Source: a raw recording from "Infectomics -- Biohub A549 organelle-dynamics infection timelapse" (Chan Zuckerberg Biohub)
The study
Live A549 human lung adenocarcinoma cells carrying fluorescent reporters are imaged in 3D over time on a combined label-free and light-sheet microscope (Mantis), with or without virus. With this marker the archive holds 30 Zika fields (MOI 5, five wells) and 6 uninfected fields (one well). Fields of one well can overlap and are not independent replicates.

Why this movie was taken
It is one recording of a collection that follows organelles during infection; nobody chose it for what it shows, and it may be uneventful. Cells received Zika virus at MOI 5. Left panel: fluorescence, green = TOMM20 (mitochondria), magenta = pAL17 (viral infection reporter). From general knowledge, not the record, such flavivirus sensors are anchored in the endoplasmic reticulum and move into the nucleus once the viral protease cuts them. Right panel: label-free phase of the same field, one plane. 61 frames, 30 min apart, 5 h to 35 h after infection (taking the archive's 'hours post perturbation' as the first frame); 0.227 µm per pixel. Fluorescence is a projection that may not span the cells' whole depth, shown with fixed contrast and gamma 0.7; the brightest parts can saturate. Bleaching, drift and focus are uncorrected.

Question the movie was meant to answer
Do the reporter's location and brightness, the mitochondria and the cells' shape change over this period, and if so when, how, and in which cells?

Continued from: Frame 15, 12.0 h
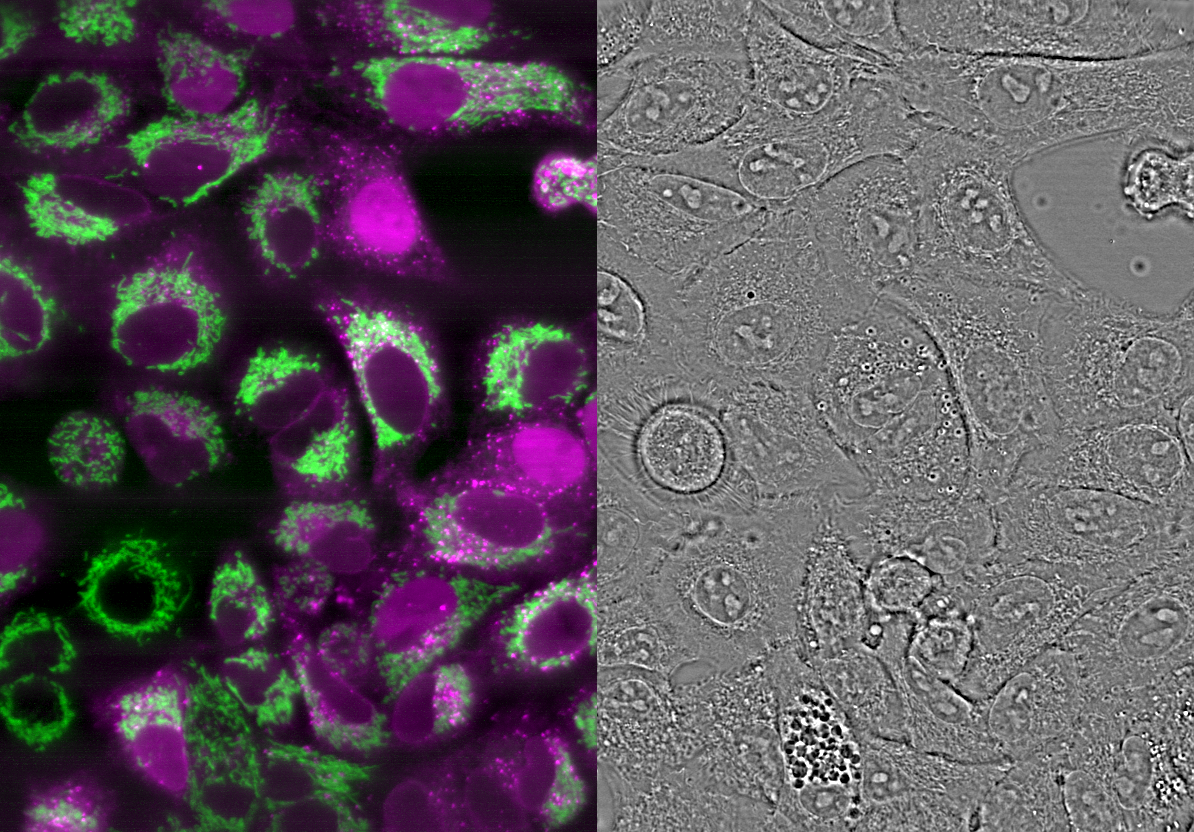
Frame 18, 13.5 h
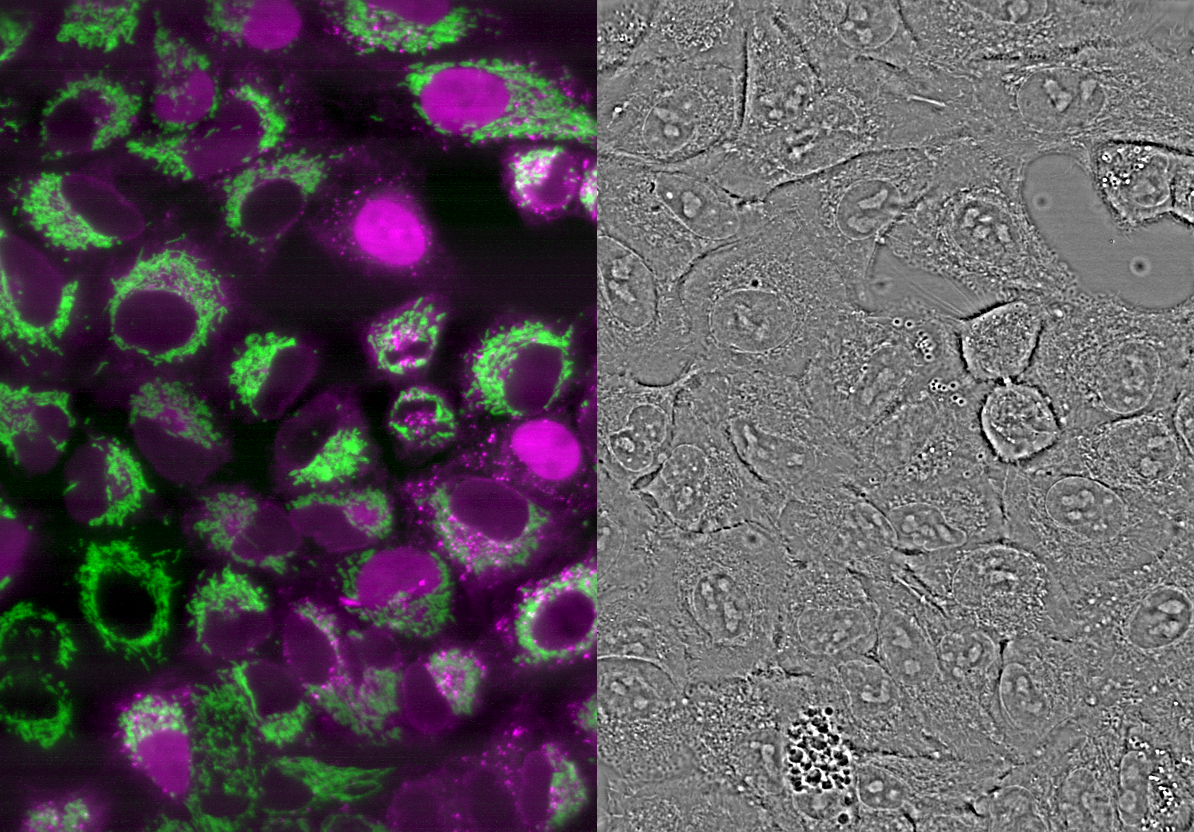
Reporter release now looks sustained in the two pAL17-rich, TOMM20-poor cells. Their nuclei stay bright through 13.5 h while the cytoplasm dims to sparse puncta, as expected if viral protease keeps freeing ER-anchored reporter for nuclear import. Neither cell divided, so mitotic mixing does not explain it. The upper one remains flat with normal-looking nucleoli in phase, so reporter release precedes any obvious damage there; with so little TOMM20, neither reveals its mitochondria. The cell that has stretched across the upper right, where its neighbour withdrew, is following: its nuclear signal has roughly doubled since 11.0 h, yet it keeps filamentous mitochondria, so it is a strong third candidate.

Elsewhere the sheet keeps dividing. The mitochondria-rich cell beside the central pair retracts at 13.0 h, leaving pAL17-rich tips, and becomes two daughters by 13.5 h. The rounded cell at the left splits by 12.5 h and its daughters flatten. The vesicle-laden cell at the upper right edge yields two cells, one with a clear nuclear zone and the other partly out of view, settling it as division rather than death. In the central pair, the pressed nuclei have separated.

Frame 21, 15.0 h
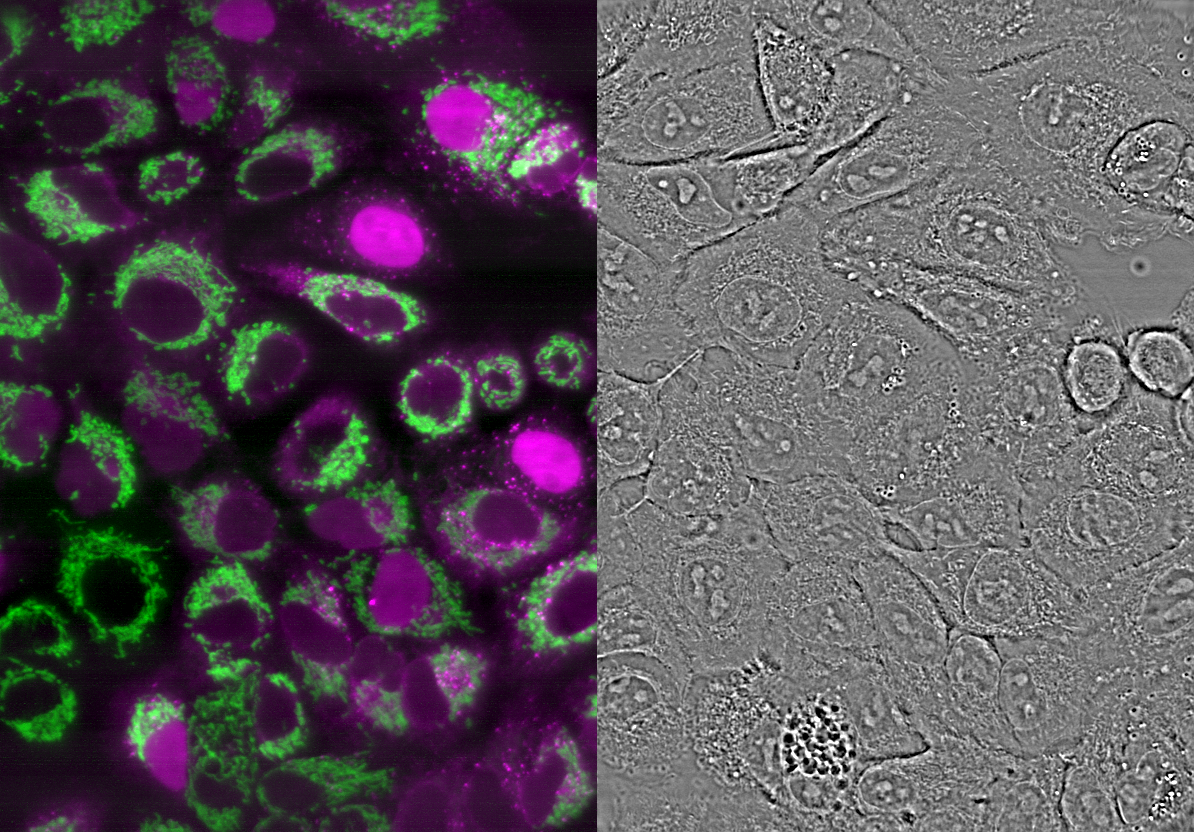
Reporter release now looks likely in a third cell. The elongated upper-right cell's nucleus brightens and becomes more compact by 15.0 h, and reporter puncta stand out around it. Rounding may add to the brightness, but the gain continues from 13.5 h, which favours protease cleavage and nuclear import. This cell has visible mitochondria: they shift to one side, against its neighbour, yet stay largely filamentous, so no mitochondrial collapse accompanies reporter release here so far. The two earlier reporter-positive nuclei stay bright and neither cell shows obvious damage. Nuclei in the lower-left and lower-centre cells are only weaker candidates.

Uninvolved neighbours keep cycling. The mitochondria-rich cell beside the right-edge reporter-positive cell loses its clear nuclear zone by 14.5 h and is two rounded daughters by 15.0 h. An upper-left cell retracts at 14.0 h, pinches at 14.5 h, and its daughters then spread. The pair born by 13.5 h has flattened, its coarse pAL17 clumps dispersing as mitochondria re-form perinuclear rings.

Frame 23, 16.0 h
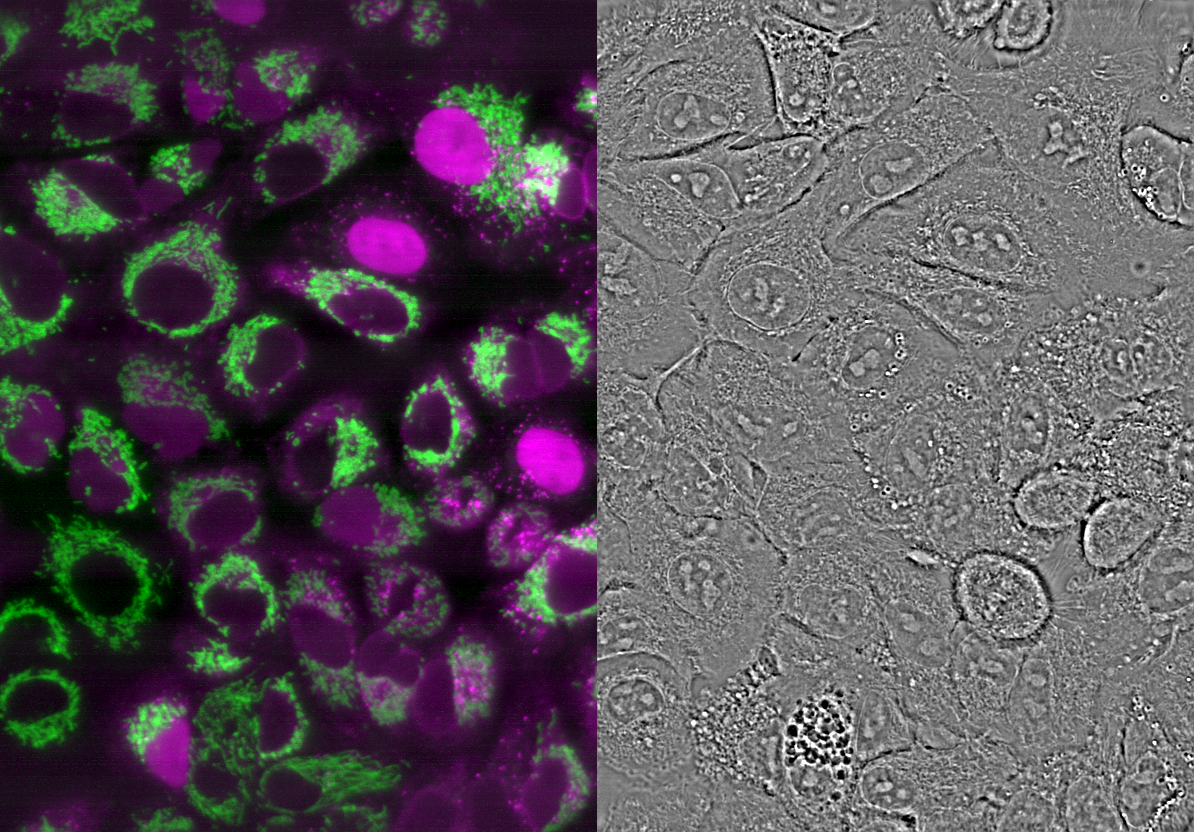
Reporter-positive and dividing cells are following separate courses. The elongated upper-right cell's nucleus broadens yet stays bright, so rounding cannot explain its signal; continued protease release and nuclear import fit better. Its mitochondria spread beside the nucleus and remain a network. The other two strong positives persist, and the lower-left cell, with sustained bright nuclear reporter and mitochondria on one side, becomes a stronger candidate.

The lower-centre candidate instead enters mitosis. Its bright nuclear pool disperses by 15.5 h, and by 16.0 h it is rounded with mitochondria and pAL17 clumps throughout. Nuclear envelope breakdown probably diluted a soluble pool, so this loss neither proves nor excludes infection; its daughters could tell.

The cell below the right-edge positive loses its nuclear zone by 15.5 h and is two daughters by 16.0 h, as is another at the top. The daughters born by 15.0 h flatten within half an hour and help close the neighbouring gap, their nuclei pressed together.

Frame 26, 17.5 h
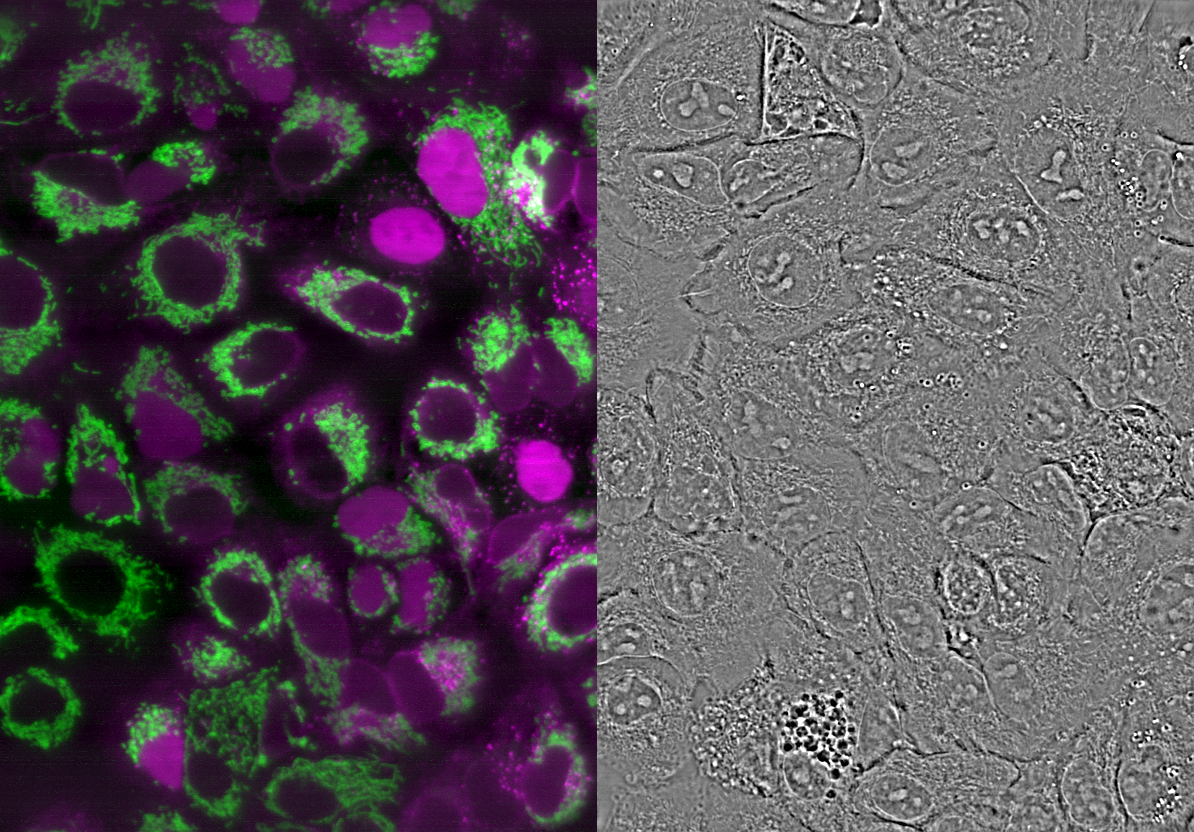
The right-edge reporter-positive cell now shows the first clear damage in a strong positive. From 16.5 to 17.5 h its cytoplasm retracts into an angular, rough, granular body and its still-bright nucleus shrinks, about five hours after nuclear gain. Early virus-induced death is plausible, but a cell near the top with only modest nuclear reporter, already drawn into a triangle by 15.5 h, now develops a frothy interior, so other stress can look similar. Shrinkage may itself concentrate the nuclear signal.

The other strong positives remain spread. The elongated upper-right cell's mitochondria extend as distinct filaments around its bright nucleus, so reporter release is still not accompanied by mitochondrial collapse there.

The lower-centre candidate pinches at 16.5 h and is two daughters by 17.0 h; by 17.5 h both have moderately bright re-formed nuclei. Re-import of soluble reporter would explain this, though their compactness leaves infection unproven. The pair below the right-edge positive flattens by 16.5 h, its clumps dispersing and nuclei reappearing.

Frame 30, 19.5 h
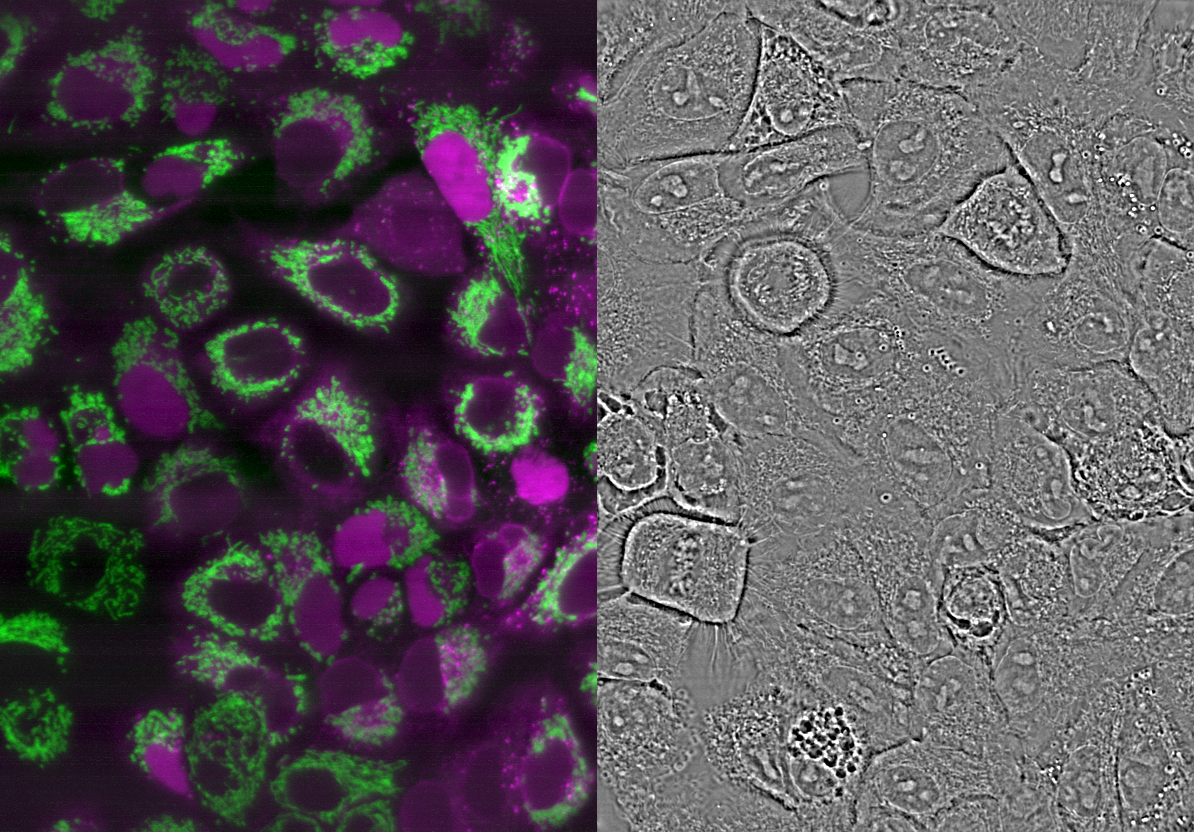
One of the strongest reporter-positive cells, the flat upper TOMM20-poor one, has probably entered mitosis. Its nucleus rounds by 19.0 h; by 19.5 h the bright oval is gone, weak pAL17 fills the whole contracted cell, and phase shows no nuclear outline around its granular centre. Nuclear envelope breakdown would release a soluble nuclear pool like this, supporting cleaved reporter and suggesting infection has not blocked mitotic entry. Rupture during death is possible; daughters would decide.

Two pAL17-poor neighbours also round with retraction fibres and mitochondria spread throughout; the left one shows a metaphase-like band.

The right-edge positive deteriorates further, its still-bright nucleus becoming ragged while its body stays granular. One lower-centre daughter flattens, then contracts again by 19.0 h, and two cells at the left edge with moderate nuclear reporter retract, so stress may be spreading. The frothy triangular cell instead clears around a visible nucleus, so its change was at least partly reversible. The elongated upper-right positive draws its mitochondria into a tail of long filaments, still without collapse.

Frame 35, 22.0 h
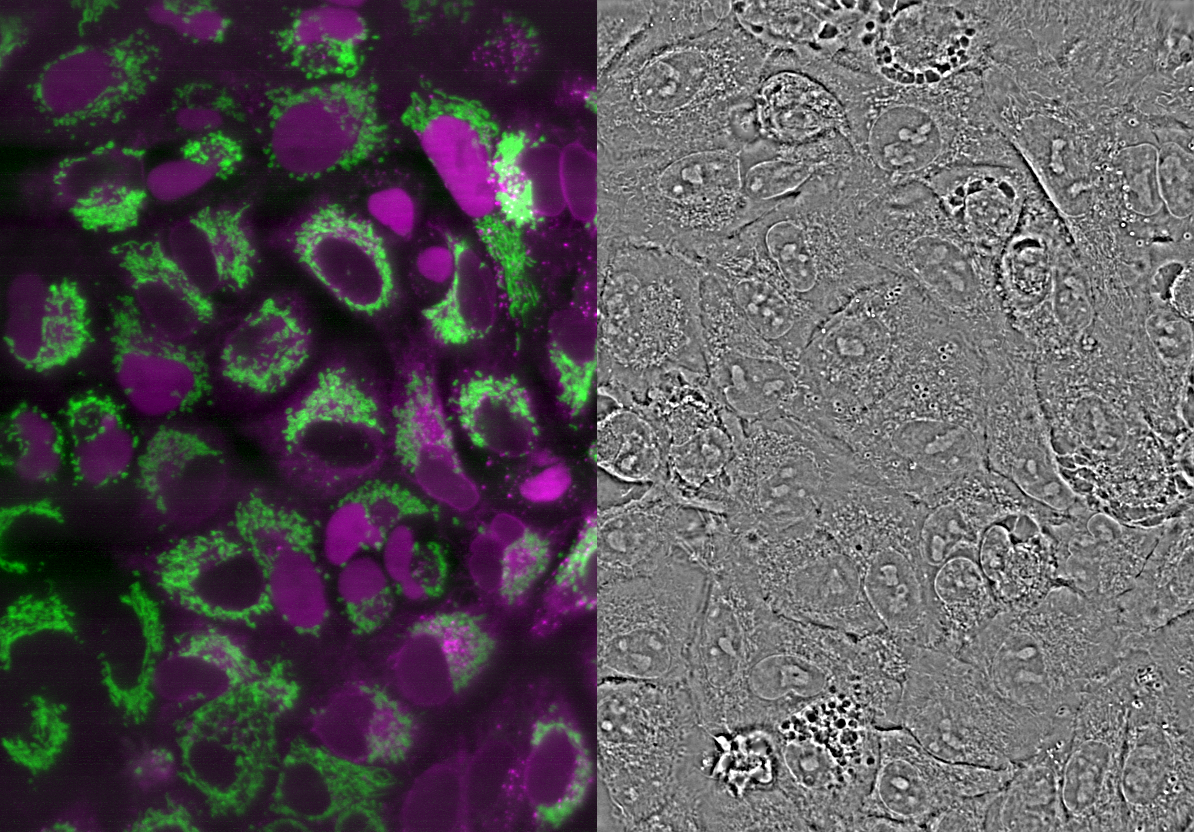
The flat upper reporter-positive cell did enter mitosis, and it finishes division. It is fully rounded by 20.0 h and two cells by 21.0 h, and pAL17 is concentrated in two small, bright nuclei by 21.5 h. Nuclear re-import of a soluble pool explains this well, so the earlier loss was dispersal rather than rupture; the reporter-positive state has passed to both daughters. One is ringed by vacuoles or blebs at 22.0 h, so their health is uncertain.

The lower-left positive instead appears to die. Its bright nucleus persists to 20.5 h, but by 21.0 h the cell has collapsed into a rough body and lost most pAL17 and TOMM20 signal, then shrinks to a refractile remnant. That abrupt loss suggests membrane rupture; infection is a plausible cause.

The frothy triangular cell rounds again by 21.5 h, so its recovery did not last, and a reporter-positive cell at the top becomes vacuolated. The two pAL17-poor mitoses yield daughters by 20.0 h that flatten with dim nuclei and filamentous mitochondria. The elongated positive still shows no mitochondrial collapse.

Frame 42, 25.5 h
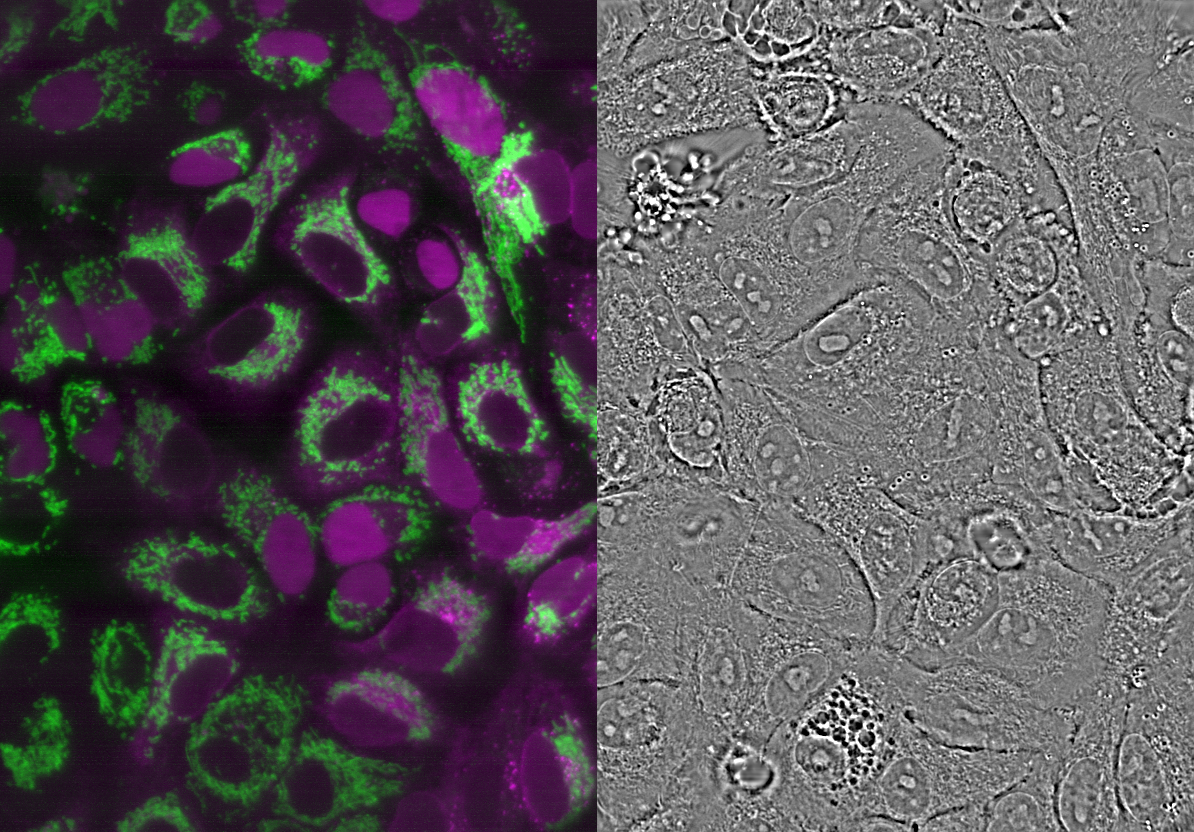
Cell death is now spreading, and it no longer tracks neatly with reporter release. In the lower-centre cluster, a small cell with bright nuclear pAL17 and a vacuolated body contracts by 24.0 h, then breaks into blebs and loses its fluorescence by 24.5 h, leaving a refractile remnant. An upper-left cell with a dim nucleus and filamentous mitochondria collapses abruptly by 25.0 h; it may have been infected without reporting, or died from unrelated stress. The shrunken right-edge positive behaves differently: its nuclear signal fades in steps from 22.0 to about 24.5 h, while its granular, vacuolated body keeps its outline. Slow leakage, or the nucleus leaving the imaged depth, fits this better than sudden membrane rupture, so its death is not established.

Reporter release does not bring prompt death everywhere. The two reporter-positive daughters keep bright nuclei, the smaller one enlarging to match its sister, and the vacuoles around one recede, though both stay compact. The vacuolated positive at the top flattens around a clear nucleus. The elongated positive stretches its mitochondria into longer filaments, still without collapse, some ten hours after nuclear gain. Few divisions are evident, although a cell at the right edge retracts at 23.5 h and may be dividing partly out of view.

